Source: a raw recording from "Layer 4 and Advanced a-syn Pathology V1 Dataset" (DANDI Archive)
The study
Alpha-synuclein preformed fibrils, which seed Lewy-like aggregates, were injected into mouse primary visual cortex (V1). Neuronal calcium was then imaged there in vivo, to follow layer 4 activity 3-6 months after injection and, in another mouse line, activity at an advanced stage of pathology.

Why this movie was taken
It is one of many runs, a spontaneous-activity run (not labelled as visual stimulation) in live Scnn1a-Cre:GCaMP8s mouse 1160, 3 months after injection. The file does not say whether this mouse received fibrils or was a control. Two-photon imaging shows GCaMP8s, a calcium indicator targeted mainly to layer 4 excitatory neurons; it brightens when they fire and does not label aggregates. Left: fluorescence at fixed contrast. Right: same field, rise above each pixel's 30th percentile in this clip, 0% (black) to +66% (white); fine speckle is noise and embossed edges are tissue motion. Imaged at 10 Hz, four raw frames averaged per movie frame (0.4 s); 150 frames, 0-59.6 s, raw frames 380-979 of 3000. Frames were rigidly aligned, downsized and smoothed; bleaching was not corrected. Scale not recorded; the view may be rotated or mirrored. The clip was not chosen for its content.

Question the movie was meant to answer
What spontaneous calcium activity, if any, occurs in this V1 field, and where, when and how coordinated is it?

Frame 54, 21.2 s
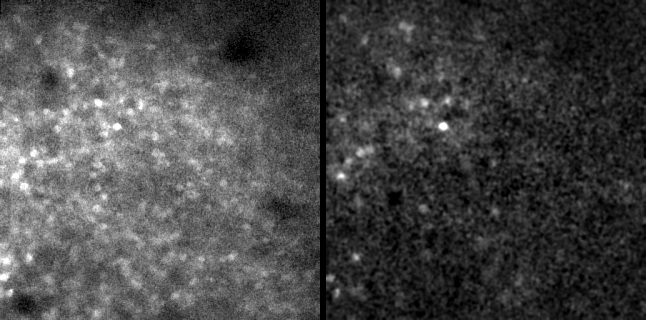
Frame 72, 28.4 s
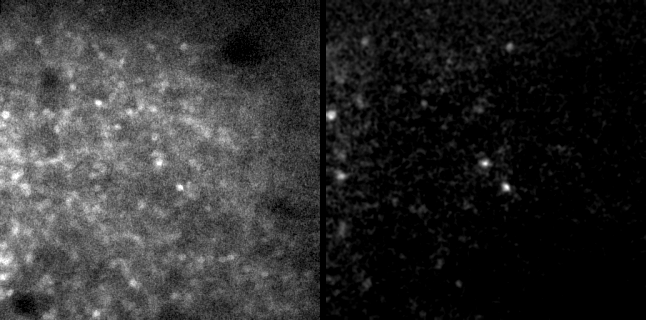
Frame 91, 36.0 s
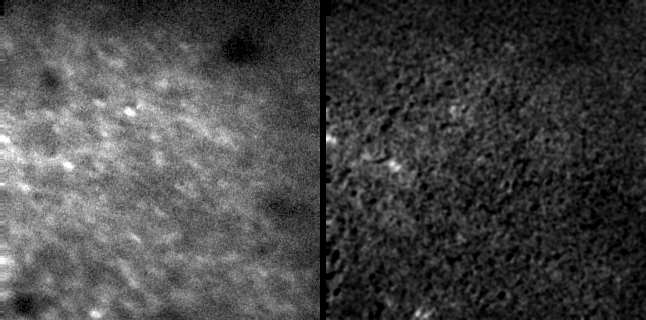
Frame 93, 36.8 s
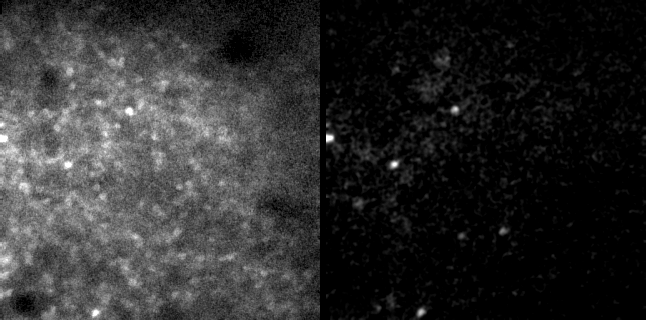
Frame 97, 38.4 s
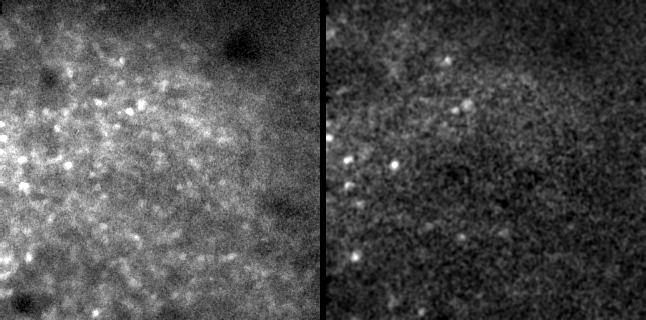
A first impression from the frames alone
Neurons of other bouts appear as dark spots when the upper-left group fires, and the reverse. Seen: at 21.2-23.6 s, with the upper-left group bright, small dark spots lie at or very near the left-of-centre neuron that is strong at 30-34 and 45-53 s. Similar dark spots fall near the upper-central cell at 22.0 s and near the left-side cell active at 36-39 s at 25.2 s. At 49.6 s the dark area includes the position of the upper-left leader. Inference: groups may be mutually exclusive, with inactive members at their quietest while another group is active, perhaps through shared local inhibition. A cell often active has a raised 30th-percentile baseline, so a dark spot may only mean no firing under a shared glow. Slow focal drift could also reverse which cells are bright, although the upper-central and left-side cells being bright both before and after their dark moments argues against one monotonic drift.

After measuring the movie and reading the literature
Silent cells look dark while others glow
In one minute of film two sets of nerve cells tend to be active at different times, and a silent set shows as dark dots against the glow, but these cells are mostly just at rest and nothing shows that one set shuts the other down.

First, what went against the strong claim. Mutual suppression needs (a) silent cells below rest, (b) opposition that generalises, (c) an axial reference and (d) a behaviour trace. (a) came out mixed, (b) held in one of two half-clip tests and in none of four other movies, and (c) and (d) cannot be run.

Seen: in this spontaneous minute, layer 4-targeted neurons fire in bouts of several seconds, and different sets dominate at different times. While the upper-left set is bright (20.8-26 s), 8 of the 12 darkest right-panel spots sit on frequently active somata whose zones cover 4.7% of the field. The reverse, upper-left cells dark at about 49-51 s, is weak and diffuse: about 5 points, with 4-5 of 11 darkest spots on active cells.

I first put the spots down to the 30th-percentile baseline. A fixed low baseline contradicts that: at the 5th percentile the left-of-centre cell goes from -10.1 to -16.6 points. The spots reflect a real difference: surrounding glow rises while the silent soma has lost the contrast it has when active. That is not the same as being pushed below rest. Raw soma brightness is not at its minimum, and 4 of 6 named cells match their lowest contrast elsewhere; left-of-centre and left-side are lower. Across inactive cells, 14 of 101 fall below their own outside minimum in the upper-left bout, which is ordinary; at 47-52 s it is 30 of 122, the most of any window, though only 6 by more than 15 units.

Alternation is better supported than suppression. Among 65 cells, 20.5% of distant pairs have r<-0.4, against 5.6% when cells are shifted independently. Shifting whole clusters still gives p=0.002-0.004, or 0.002-0.032 after detrending, though clusters came from the same data. Groups defined in one half oppose each other in the other half once (r=-0.74, p=0.016) and not once (r=-0.28, p=0.30). Shared arousal or movement input could produce this without inhibition; that is untested.

Axial drift is not excluded as a contributor. Background texture follows the cell axis (r about 0.97) and whole-field texture is less stable here than in four other movies (0.893 against 0.946-0.957). Sparse change and mostly single-cell steps argue that firing dominates.

The nearest opened paper describes stimulus-inactivated 'offsembles' in mouse visual cortex (PMC11015011). The record is silent, no source paper was found, and fibril status is unknown, so nothing bears on synuclein.

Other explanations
1. Active suppression of one group by the other (about 12%). For: negative pairs exceed a null that shifts whole clusters (p=0.002-0.032; clusters were drawn from the same data, so this is optimistic); one held-out half at p=0.016; 30 of 122 and 20 of 39 cells below floor at 47-52 s, the most of any window; left-of-centre and left-side below their other windows. Against: other held-out half p=0.30; 0 of 4 other movies held out; upper-left bout unexceptional (14 of 101); only 4 of 101 and 6 of 122 fall by more than 15 units.
2. Axial drift (about 10% as main cause; a contribution is not excluded). For: background texture away from active cells follows the cell axis, |r|=0.96-0.97, more than in the other movies (best 0.67-0.92); whole-field texture agreement 0.893 here against 0.946-0.957 elsewhere; the cell axis correlates -0.7 with time; vessel correlations reach -0.55. Against: noise-corrected off-cell texture agreement 0.96 between epochs (the mask removes the most changeable cells); sharpness r=-0.14; shifts at most 0.08 px; change map sparse, kurtosis 28 against 2.6; of the 10 largest steps, 7 occur in a single cell. A z-stack test cannot be run.
3. Annulus over-subtraction: unlikely; quiet slope 1.06, blank 0.96, and regression leaves 24.5% negative pairs.
4. Clipping flattens bright somata (84-97% of pixels in several) but cannot make dark spots.

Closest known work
Nearest opened: PMC11015011 (passages): ensembles in awake mouse visual cortex include active 'onsembles' and inactivated 'offsembles', with faster calcium decay during the inactivating stimulus. Same: one subset active while another is silent. Differs: stimulus-evoked, repeated, with a decay-time test. Left as new here: at most a spontaneous, layer 4-targeted, single-minute example without proof of suppression.
PMC8643497 (passages): fibril-seeded mice, layer 2/3 somatosensory cortex, raised spontaneous activity and whisking-related correlations; no opposed groups in the passages read.
PMC7318612 (passages): axial motion alters brightness and biases synapses toward apparent inhibition; somata change little over a few microns.
PMC8815790 (passages): background contaminates cell traces.
PMC8032960 and PMC8376248: openings only; F0 choice alters interpretation, and spontaneous ensembles in mouse visual cortex.

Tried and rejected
The percentile-baseline artefact as the whole cause: rejected, since a low fixed baseline deepens the spots. 'Chance timing is sufficient': weakened by the cluster-shift null. Lateral motion: residual within about 0.5 px, block shifts at most 0.08 px. Monotonic drift or bleaching as sole cause of opposition: survives linear and quadratic detrending, weaker (11.5% and 8.9%). Scripts in checks failed on code errors and were re-run.
Processing: four-frame averaging cannot create multi-second dark spots; zero-clipping in the right panel hides negative values; brightness was recovered from 8-bit display pixels; only 600 of 3000 raw frames are here, so 'lowest' means lowest in this minute.

